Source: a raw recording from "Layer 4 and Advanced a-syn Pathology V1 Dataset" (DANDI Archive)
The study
Alpha-synuclein preformed fibrils, which seed Lewy-like aggregates, were injected into mouse primary visual cortex (V1), and neuronal calcium was imaged there in vivo months later. The file does not say whether this mouse got fibrils or was a control.

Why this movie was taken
It is one of many recordings collected to follow V1 activity, here a spontaneous run 13 months after injection in a live Thy1-jRGECO1a mouse; no stimulus is listed. It was not chosen for what it shows and may be uneventful. Two-photon imaging of jRGECO1a, a red calcium indicator in excitatory neurons, brighter when they fire; it does not label aggregates. Left: fluorescence, fixed contrast. Right: same field, rise above each pixel's 30th percentile in this clip, 0% (black) to +30% (white); fine speckle is noise, embossed edges are tissue motion. The clip covers 59.6 s of a longer run (raw frames 150-749 of 3000, 10 per s); 4 are averaged per frame, 0.4 s apart, then smoothed in time and space, so brief events are blurred. Frames were rigidly aligned; bleaching was not corrected. Scale not recorded; the view may be rotated or mirrored.

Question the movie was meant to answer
Does calcium fluorescence change during spontaneous activity in this field, and if so where, when and how synchronously?

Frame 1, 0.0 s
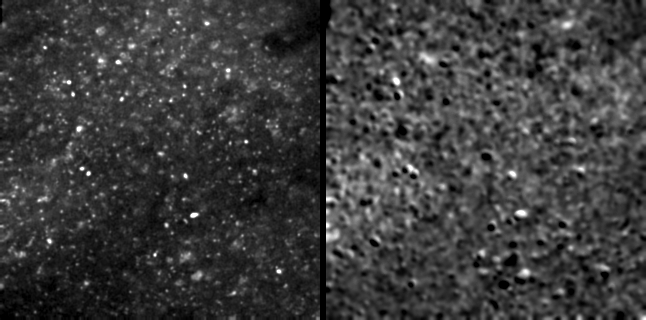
Excitatory neurons of mouse V1 fill this field, with their somata set in neuropil, the dense weave of dendrites and axons that carries their synaptic traffic. When such a neuron fires, voltage-gated channels admit calcium, which binds jRGECO1a and brightens it within tens of milliseconds; pumps and exchangers then clear the calcium over roughly a second. Without a listed stimulus, firing should come from recurrent cortical and thalamic input shaped by arousal, and the run asks whether cells fire singly or together. Alpha-synuclein aggregates could disturb that balance, but they are unlabelled and this mouse's treatment is unknown.

At the start, the cells give no clear sign of coordinated firing. Diffuse neuropil glow surrounds a few faint rings and blobs, probably somata with indicator-poor nuclei, and a dark patch near one corner may be a blood vessel. The many compact bright puncta are too small for most somata; they may be cross-cut processes, indicator accumulated in lysosomes, or age-related lipofuscin. Several carry paired bright and dark edges in the rise map, so tissue displacement explains them better than calcium entry. A few broader bright patches could be active cells or processes, but only a later rise and decay would show it.

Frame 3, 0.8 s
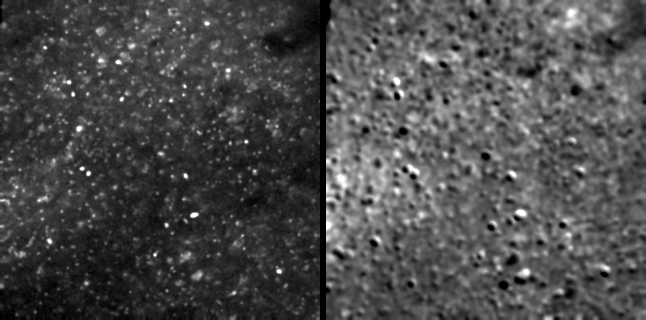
The neuropil is probably taking up calcium across the whole field, the first hint here of activity shared by many processes. Over 0.8 s its diffuse fluorescence rises about 3 to 4% in every part, including the lowest, and slightly more along one side of the field. Neuropil sums the calcium of many dendrites and axons, so a small rise spread over a wide area fits a modest wave of synaptic input and spiking in a loosely synchronized population; in other V1 recordings, neuropil signals are coherent over at least 200 µm [PMC5519560]. Few individual somata stand out, so which cells fired cannot be told.

A slight focal shift or a change in blood volume could also lighten tissue broadly. Either should change the stable bright puncta too, but these gain only about 1%, which favours a signal carried by the diffuse neuropil. The puncta keep their paired edges because the tissue sits slightly to one side of its usual position, so those edges are displacement rather than firing.

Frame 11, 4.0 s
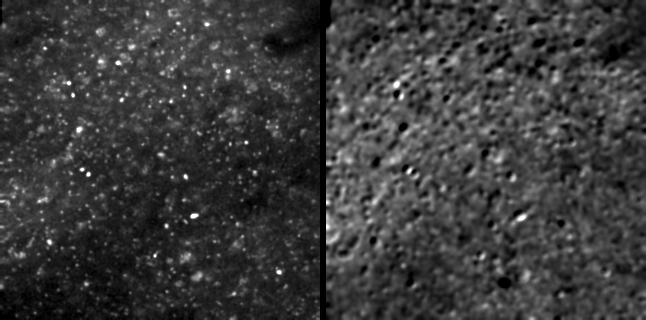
The neuropil's shared calcium rise ends here, and one compact site near the centre probably has a transient of its own on top of it. The background is highest at 2.0 s, stays raised to about 3.6 s, then falls about 2% within 0.4 s across the field. Input and spiking subsiding while pumps and exchangers clear calcium would do this; the stable puncta change much less than the haze, so defocus explains it poorly.

The central site starts to brighten by 1.2 s, before the neuropil crest, peaks at 2.0 s, falls, has a smaller second rise near 3.6 s and is fading at 4.0 s. That fits one cell or process firing two bursts. It overlies no bright punctum.

Two of the upper sites that brighten at 2.0 s stay distinct when the tissue's small sideways shift between 0.8 and 2.0 s is allowed for, though at less than half the central amplitude, so firing is plausible but less secure. A site near the left margin rises from 2.4 s and is still raised at 4.0 s, a longer episode than the others.

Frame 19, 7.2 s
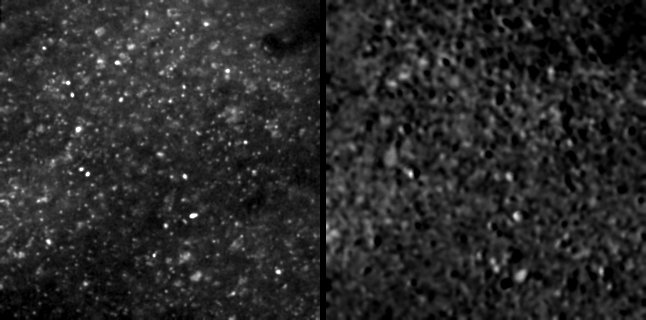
The neuropil goes through a second shared rise here, and then a fall that lateral tissue movement alone cannot explain. The diffuse background lifts from 4.8 s and peaks at 6.0 s, most toward the presumed vessel, fitting another wave of loosely synchronized input and spiking. As it begins, a soma-sized site near the vessel, faint at 4.4 s, flares at 4.8 s and is nearly gone by 5.6 s, probably one neuron's brief burst.

Between 6.0 and 7.2 s the neuropil darkens by about 4 to 9%, most near the vessel, while the paired-edge pattern reorganizes because the tissue slides sideways. Sliding moves bright spots but does not dim the whole field, and the puncta lose only about 1%, so clearance of calcium remains the better reading of the dimming; some focal change is possible.

A site left of centre brightens from 5.6 s, peaks at 6.0 s and fades over about a second, a candidate firing neuron, leaving a faint broader patch beside it. The probable soma low in the field stands out at 7.2 s mainly because the neuropil around it darkens: its own brightness hardly changes, so no burst is shown there.

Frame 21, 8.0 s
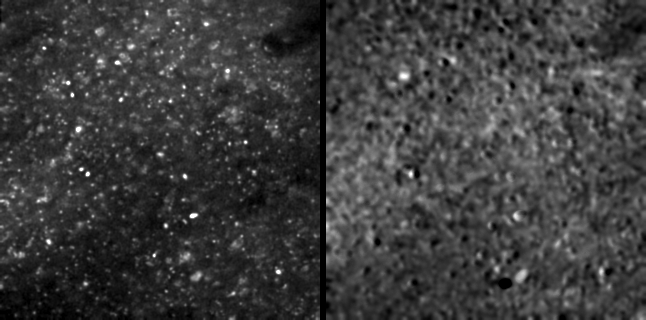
The neuropil is probably entering a third shared calcium rise. From 7.2 to 8.0 s its diffuse background gains about 3 to 6% in every part of the field, most near the presumed vessel and centre. Such breadth fits many dendrites and axons receiving loosely synchronized input. The stable puncta gain only about 1.5% meanwhile, so tissue returning to focus can account for a part of the rise at most.

One compact site in the upper left, weakly raised since 6.4 s, sharpens into a bright spot at 8.0 s, possibly a soma or dendrite firing within the wave. A short streak beside the vessel appears by 7.6 s and is still there at 8.0 s; it could be a process or motion at a tissue edge.

The patch left of centre merges into the rising background, while the low probable soma stays steady. The dark spot beside that soma is a separate small body whose own brightness swings down and up while the soma does not change with it, so it says little about whether the soma moved or fired.

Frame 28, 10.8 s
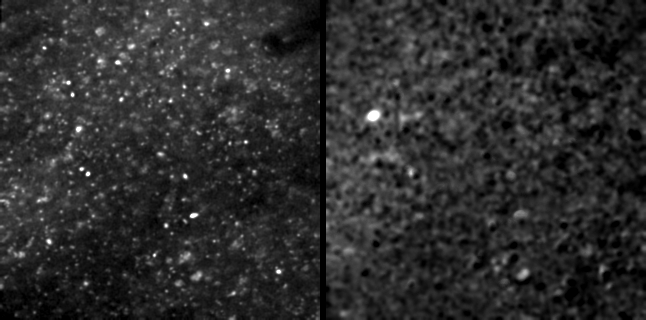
Several neurons or processes probably fire close together here, on the crest of a neuropil calcium rise: the most synchronous moment so far. The neuropil dips slightly near 9.2 s, climbs to its highest level yet at 10.0 s and falls nearly everywhere by 10.8 s, most near the presumed vessel.

A compact site near the centre leads, bright from 8.8 s, strongest at 9.2 s and almost gone by 10.4 s; it is the site that fired near 2.0 s. One near the left margin peaks at 9.6 s, and four or five others, mostly in the left half with one near the top, peak together at 10.0 s. Most fade within about a second, consistent with jRGECO1a, whose signal halves in roughly 0.1 to 0.4 s after spiking stops in mouse V1 [PMC6181368, PMC4846379].

One compact site on the left behaves differently. It starts at 9.6 s, grows to about 40% above its surroundings at 10.8 s and is still bright as the neuropil dims. With no dark partner and no matching tissue shift, it is the clearest single firing cell or process yet.

The dark body beside the low probable soma returns to the background level by 9.6 s while the soma stays unchanged.

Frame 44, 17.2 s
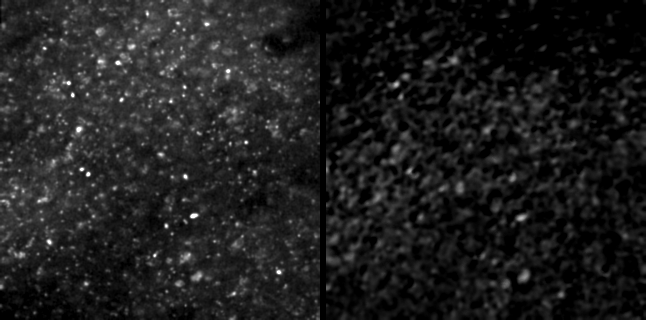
The neuropil keeps rising and falling every two to three seconds here, with few strong single-site events. Its diffuse background is lowest near 11.6 s, up by about 5% at 12.8 s, dips at 13.6 s, is raised again at 14.4 to 14.8 s and once more at 16.4 s, then drops about 5% to a trough at 17.2 s, lowest near the presumed vessel. Loosely synchronized input could cause such swings. The tissue shifts slightly near 13 s, which embosses the rise map, but the puncta change by only 1 to 2% and not in step with the background, so movement and focus explain little of the swing itself.

The compact site on the left, at its peak at 10.8 s, falls smoothly to a faint residue by 12.0 s and is gone by 12.8 s. That decay strengthens the case for firing. A compact site low on the right is bright at 12.8 s and gone by 13.6 s, perhaps another brief transient, and one on the left does the same near 14.8 s.

The low probable soma dims slightly and does not brighten again at 17.2 s; it only stands out more when the neuropil is dark. Its small neighbour is now raised.

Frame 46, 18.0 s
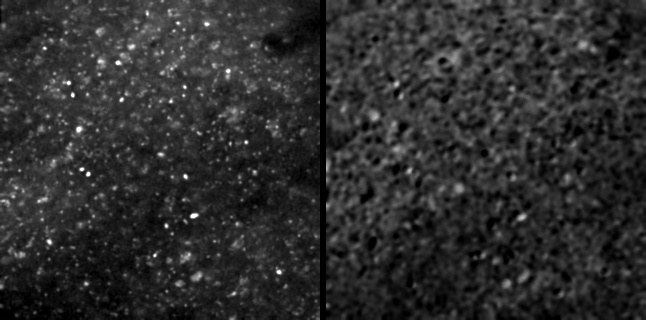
The neuropil probably starts another shared calcium rise. Its background barely lifts by 17.6 s, then gains about 4% by 18.0 s across the field, most in the upper tissue including beside the presumed vessel and least low down. Loosely synchronized input to many dendrites and axons could do this within 0.4 s. The tissue hardly moves in this step and the puncta sharpen by less than 1%, so returning focus contributes little; the streaked texture is mostly lost under the brighter background.

Many bright puncta now sit as dark spots within the raised neuropil. jRGECO1a accumulates as fluorescent, non-responsive material in lysosomes in cortical neurons [PMC4846379], also in the Thy1 lines [PMC6181368]. Such puncta would stay near baseline while the calcium around them rose, which favours a real neuropil signal, although small displacements also darken some of them.

The compact left site that fired strongly at 10.8 s brightens again at 18.0 s, and another site appears beside the vessel at the same time; both may be firing neurons. The low probable soma is essentially unchanged.

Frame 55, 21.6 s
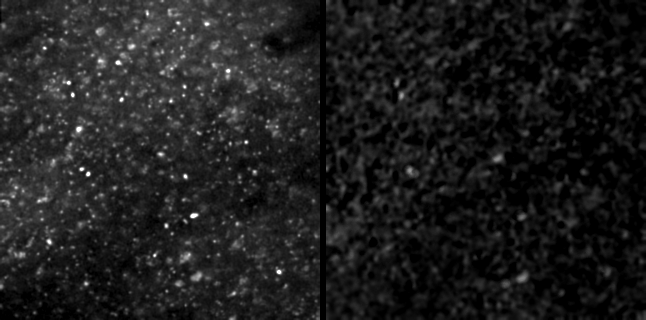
A cell or process at the presumed vessel's edge probably fires one of the strongest bursts so far, as the neuropil's shared rise peaks. Its compact site starts at 18.4 s, reaches about 45% above its surroundings at 18.8 s, is still bright at 19.2 s and nearly gone by 20.0 s. A small crescent at the vessel margin brightens in raw fluorescence in step, and the burst keeps its full size when tissue movement is removed, so firing explains it better than motion at a dark margin.

The neuropil is highest at 19.2 s, falls by 20.0 s and is lowest at 21.6 s. The puncta change by only about 1.5%, so calcium clearance fits better than defocus.

Other sites fire around this crest. The left site is raised at 18.0 to 18.4 s and flares again at 20.0 s as the neuropil falls, together with a second upper-left site. The central site peaks at 18.8 to 19.2 s, fades, and returns at 21.6 s, probably one cell firing twice.

Many dark puncta vanish as the tissue returns to its usual position, so displacement had made part of that pattern. The low soma is steady throughout.

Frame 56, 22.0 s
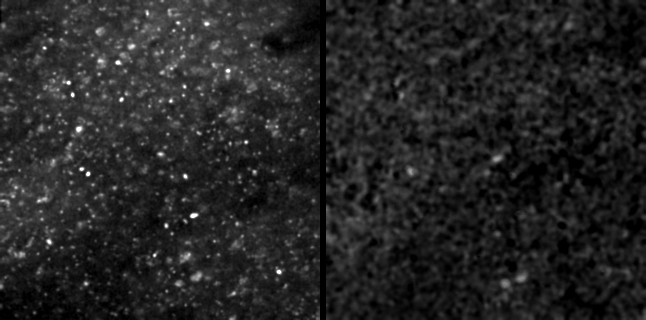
The neuropil may be starting another shared calcium rise, but it is small so far. Its background gains about 2% within 0.4 s, mainly across the left and upper field, while the tissue right of centre stays patchily dark. The tissue barely moves in this step, although two upper-left puncta lose some of their bright-and-dark pairing, so a slight change of position contributes at most a little.

The central site stays raised for a second frame, fitting continued firing in the cell or dendrite that was also active near 19 s. The raised site left of centre overlies two compact bright puncta, so a position offset is at least as likely there as a firing soma.

Low in the field, the probable soma changes little while its small neighbour brightens distinctly. That difference is easier to explain by separate fluorescence changes in two bodies than by one common shift, though uneven refocusing remains possible.

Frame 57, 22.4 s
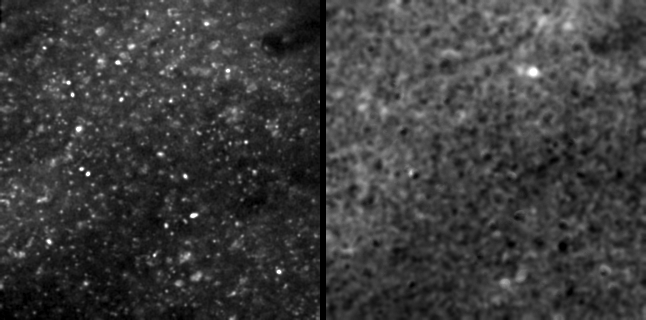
The neuropil probably takes up calcium abruptly across the field, in the largest shared rise so far. Its background gains about 6% within 0.4 s, most in the upper and left tissue and least low down. The stable puncta do not brighten or sharpen and the tissue hardly moves, so a change in focus, light level or blood volume explains this poorly; the puncta turn dark in the rise map because the neuropil around them rises and they do not.

A site between the centre and the presumed vessel goes from inconspicuous to the top of the rise scale, with a fainter companion beside it. In raw fluorescence an elongated body brightens there, so a firing neuron is plausible, and the companion may be part of the same cell. A fainter site nearer the top rises with it.

The central site drops to nothing within 0.4 s despite the rising neuropil. That is fast but possible, because jRGECO1a signals halve in roughly 0.1 to 0.4 s in mouse V1 [PMC6181368, PMC4846379], so it does not speak against firing. Low in the field, the soma and its neighbour hold their brightness and only lose contrast as the neuropil rises.

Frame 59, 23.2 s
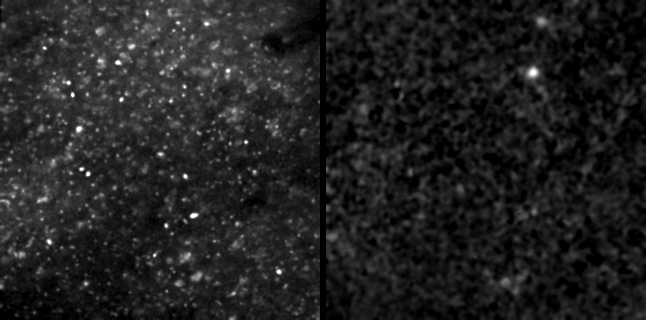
A neuron or dendrite between the centre and the presumed vessel probably completes its burst here and starts clearing calcium. Its site peaks at 22.8 s, about 40% above its surroundings, and is down to about 24% at 23.2 s, still the strongest in the field. It holds its place with no dark partner, so firing explains it. A second site nearer the top, only faint at 22.4 s, peaks at the same moment and is dimmer but distinct at 23.2 s, and a few weaker sites elsewhere crest with them. These cells or processes therefore probably fired together, on top of the shared neuropil rise.

The neuropil stays raised at 22.8 s, then drops about 6% almost everywhere within 0.4 s. Such a fall is not too steep for this indicator, whose signal halves within about 0.1 to 0.4 s in mouse V1 [PMC6181368, PMC4846379]. The puncta lose only about 1% and the tissue shifts little, so subsiding activity is a better explanation than a focus change. The low probable soma stays weakly raised.

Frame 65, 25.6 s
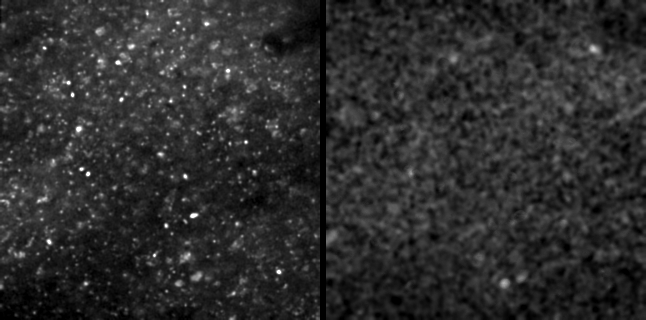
The neuropil falls further and then probably rises again, more slowly than at 22.4 s. Its background reaches a trough at 23.6 s, lifts mainly in the upper field by 24.4 s, pauses, then climbs across nearly the whole field to a crest at 25.6 s, a gain of about 4 to 8%, most near the presumed vessel. The tissue barely moves and the puncta change much less, so loosely synchronized input explains this better than displacement; some focal change is possible.

The neuron or dendrite between the centre and the presumed vessel drops to a faint residue by 23.6 s and lingers weakly to about 24.8 s, consistent with calcium clearance. The site nearer the top is almost lost at 23.6 s, flares at 24.4 s and is nearly gone by 25.2 s, probably a second burst about 1.6 s after its first. By 25.6 s the site at the vessel's edge that fired near 18.8 s brightens again, with a fainter one in the upper left.

The low probable soma does not strengthen: its brightness is flat and it merely stands out when the neuropil is dark, so nothing here shows firing in it.

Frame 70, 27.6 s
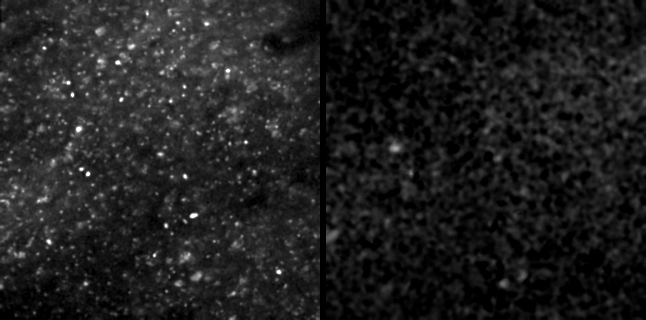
The neuropil has a regional rise here, limited to one part of the field. Its background dims through 26.0 s, lifts abruptly at 26.8 s in the upper field, by up to about 5% toward the presumed vessel, while the lowest tissue does not change, then falls until nearly all of it is dark at 27.6 s. The puncta neither sharpen nor blur in that step and the tissue is still, so local synaptic input is more likely than tilt or defocus.

Single sites fire around it. The vessel-edge site is raised from 25.6 s and again at 26.8 s with the local rise. The central site is weakly raised from 26.0 s and still so at 27.6 s. An upper-left site holds a modest rise from 26.0 to 26.8 s; it keeps its place despite a dark neighbour, so firing is at least as likely as displacement. One soma-sized site on the left brightens at 27.2 s and grows as the neuropil darkens, a candidate firing neuron. A site at the left margin stays raised to 27.2 s and starts to fade, though motion at the image border could contribute.

The low probable soma continues only a slow decline.

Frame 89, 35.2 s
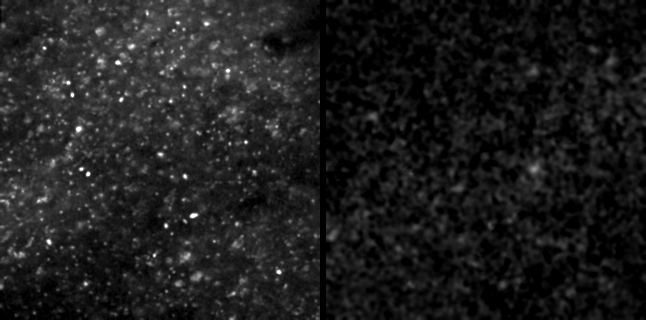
A cell or process on the left probably fires here while the surrounding neuropil is quiet, the clearest separation yet between single-site and shared activity. It is the site that burst at 10.8 s. It brightens from 32.4 s, peaks at 33.2 s, when the neuropil is in a trough, stays raised to 34.8 s and leaves a faint residue at 35.2 s. Such a plateau suggests repeated spiking, because a single burst would be cleared sooner.

Not all sites act alone. The soma-sized site near the vessel that fired at 4.8 s flares again at 32.4 s, on a small neuropil rise mostly in the upper and left field, and is gone by 33.6 s. Neuropil fluorescence also rises at 30.0 s, mostly in the upper field, reaches a trough at 31.2 s, and climbs again from 34.0 s to a crest at 34.8 s. A compact site low in the field joins at 34.4 s, weaker ones at 34.8 s and one right of centre at 35.2 s. The tissue is almost still throughout, so displacement explains these events poorly.

The left soma-sized site is gone by 28.8 s, supporting brief firing. The low probable soma continues its slow decline and is lost by 34.0 s, more like bleaching or drift than prolonged firing.

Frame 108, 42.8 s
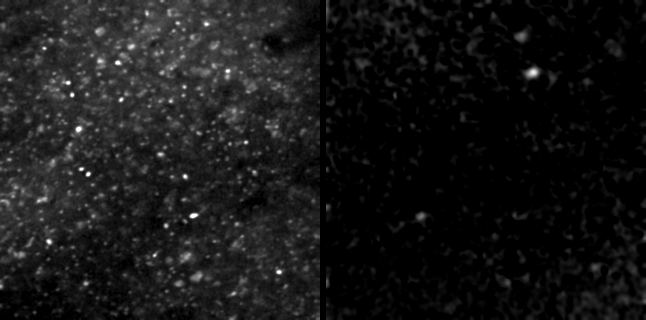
A neuron between the centre and the presumed vessel probably fires its strongest burst so far, starting with other sites on a shared neuropil rise and then outlasting it. Its site is raised briefly at 37.6 s, then climbs from 40.8 s, reaches about 45% above its surroundings at 41.6 s, holds near 39% to 42.4 s and is about half at 42.8 s. A matching elongated body brightens in raw fluorescence. The plateau of more than a second suggests sustained spiking.

The neuropil crests twice: at 37.2 s, mostly in the upper field, and at 41.2 s, nearly everywhere. With the second crest the site nearer the top and one low on the left brighten together with this neuron. The top one fades by 42.0 s, the left one stays raised to 42.8 s, and another upper-field site flares at 42.4 s on a smaller upper rise. So the burst is not independent of the network, although it continues while most of the field goes dark.

At 42 to 42.8 s the puncta lose about 3 to 4% of their contrast, so a small focal shift or motion blur adds to the dimming there. Earlier, the site right of centre is gone by 36.4 s, and a central one is bright at 37.6 s and lost by 38.4 s.

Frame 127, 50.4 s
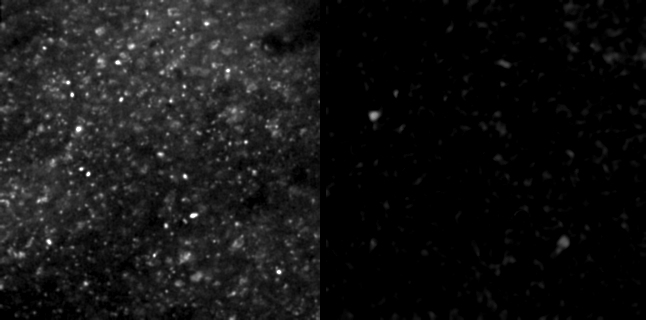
A neuron beside the presumed vessel probably fires the largest burst of the run, as one of several sites active around a shared neuropil rise. Its site begins at 44.4 s, reaches about 55% above its surroundings at 44.8 s, is still bright at 45.2 s and gone by 46.0 s. A soma-sized body brightens in raw fluorescence while the tissue is steady, so a burst explains it. It lies next to, but is not, the crescent that fired near 18.8 s.

The neuropil lightens almost everywhere at 44.8 to 45.2 s, most in the upper tissue, and again, just as strongly, at 46.8 to 47.2 s. Sites low on the right and on the left peak at 45.2 and 45.6 s, shortly after the first crest, so activity here is loosely clustered.

The burst between the centre and the presumed vessel is over by 43.2 s; slanted streaks at 44.0 s mark a small sideways shift that then holds. Later activity is more scattered. The low-right site fires again at 49.2 s and is gone by 50.0 s, with an upper-field site raised from 48.4 to 49.6 s. The left site stands out at 50.0 to 50.4 s with a soma-like patch low on the right, as the neuropil darkens.

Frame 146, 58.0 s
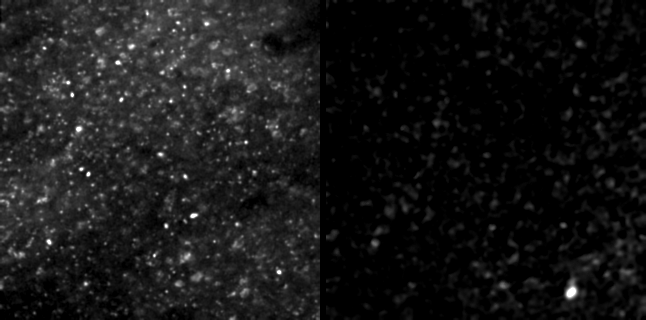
A neuron low on the right probably fires two separate bursts here, of about equal size. Its site rises at 52.8 s, is about 35% above its surroundings at 53.2 to 53.6 s, is gone by 54.4 s, and rises again from 57.2 s to the same level at 57.6 to 58.0 s. Each time a ring-shaped soma brightens in raw fluorescence. The horizontal streaks around the first burst mark a sideways offset that was already in place before the cell brightened, so motion does not make that burst.

The neuron between the centre and the presumed vessel fires weakly at 52.4 s and clearly at 56.8 s, fading within about a second. The two cells therefore alternate rather than burst together. The left site and the other low-right patch seen at 50.4 s are lost by 51.6 s, fitting brief bursts followed by clearance.

The neuropil dips at 51.2 s and recovers by 52.0 s, and brightens by a few percent from 56.0 to 58.0 s. In both, the puncta change nearly as much as the background, so focus contributes more than in earlier swings. The near-black look of the rise map comes partly from uncorrected bleaching, so this apparent quiet does not prove that shared input ceased.

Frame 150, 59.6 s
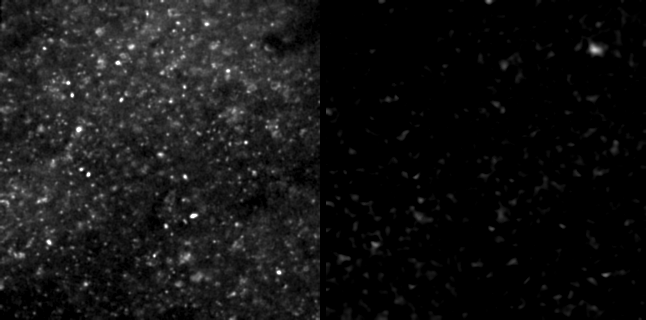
The neuron low on the right probably ends its second burst and clears calcium. Its soma-sized site falls from about 36% at 58.0 s to about 21% at 58.4 s, is a faint residue at 58.8 s and gone by 59.2 s. This decay within about a second, without a dark partner, strengthens the case for firing. The neuropil dims by about 3% meanwhile, and the puncta lose contrast with it, so part of that field-wide darkening is probably focus.

At 59.2 to 59.6 s the compact site at the presumed vessel's edge flares again. It is the same crescent that fired near 18.8 s, and the tissue hardly moves in this step, so a soma or dendrite firing is more likely than displacement. Still, the clip ends before any decay can test it.

Overall, calcium probably changes in a small set of cells or processes, each firing brief bursts at its own times but more often on the crests of neuropil rises than between them. Those rises recur every few seconds through most of the run. Most are too weakly shared by the stable puncta to be focus or light changes, though late ones are partly confounded.

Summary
V1 excitatory neurons admit calcium when they spike, brightening jRGECO1a, and then pump it out; neuropil sums this signal over many dendrites and axons. In this spontaneous run, about a dozen cells or processes probably fired brief bursts, several of them more than once. A central site was brightest at 2.0 and 9.2 s. One on the left peaked at 10.8 s and again at 33.2 s. One at the presumed vessel's edge peaked at 18.8 s. One between the centre and the vessel peaked at 22.8, 41.6 and 56.8 s. A neuron beside the vessel peaked at 44.8 s. One low on the right peaked at 49.2, 53.2 and 58.0 s. The strongest reached 35 to 55% above their surroundings. Most faded within about one to two seconds, as expected for jRGECO1a, whose signal halves within about 0.1 to 0.4 s in mouse V1 [PMC6181368, PMC4846379].

The neuropil rose by a few percent every few seconds, with crests near 2.0, 6.0, 10.0, 19.2, 22.4, 25.6, 37.2, 41.2, 44.8 and 46.8 s, perhaps from loosely synchronized input. Fluorescence also fell by about 14% over the minute, so bleaching makes late rises look weaker than they were.

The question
Yes, fluorescence changes, at two scales. Scattered compact sites show probable calcium transients, best at 10.8 s (left), 18.8 s (vessel edge), 22.8 and 41.6 s (between centre and vessel), 44.8 s (beside the vessel), and 53.2 and 58.0 s (low right). These keep their place and size when tissue movement is removed, and raw fluorescence brightens with them. They do not all fire at once, but they are not independent: several crested together at 9.6 to 10.0 s, 22.8 s, 41.2 s and 45 s, and site peaks fell on neuropil crests more often than chance. Some, as at 33.2 s, occurred in a neuropil trough. The broad rises are probably mostly calcium, because the stable puncta, which focus, light or blood-volume changes should affect too, usually changed far less. The swings near 42 to 43 s and after 50 s are less certain, since the puncta changed with them. The flare at 59.6 s is at a site that had fired before, but its decay is not seen. Nothing here shows an effect of alpha-synuclein; similar neuropil swings occur in other recordings of this study, and no treatment is given.

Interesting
1. The same few sites burst repeatedly while most tissue stays inconspicuous. A small, more excitable subset could dominate spontaneous activity. Confidence is high for repetition and low for a special subset, since weak or out-of-focus cells would be missed. Event counts per segmented cell over the full run and other sessions would test it.

2. Single cells seem to fire preferentially on neuropil crests, yet each joins only some of them. Cells could be sampling a shared input with their own thresholds, as in other V1 recordings where neuropil is far more coherent than pairs of cells [PMC5519560]. Confidence is moderate; residual neuropil light in each site could add to the coupling. Longer traces with neuropil subtraction, tested against shuffled times, would settle it.

3. The neuropil swings recur irregularly, every two to five seconds, and are often strongest in the upper field. They could reflect arousal-linked input or a slow cortical rhythm, with movement adding to some. Confidence is high that they recur and low on what drives them. Pupil, locomotion and anaesthesia records, with a calcium-insensitive channel, would help decide.

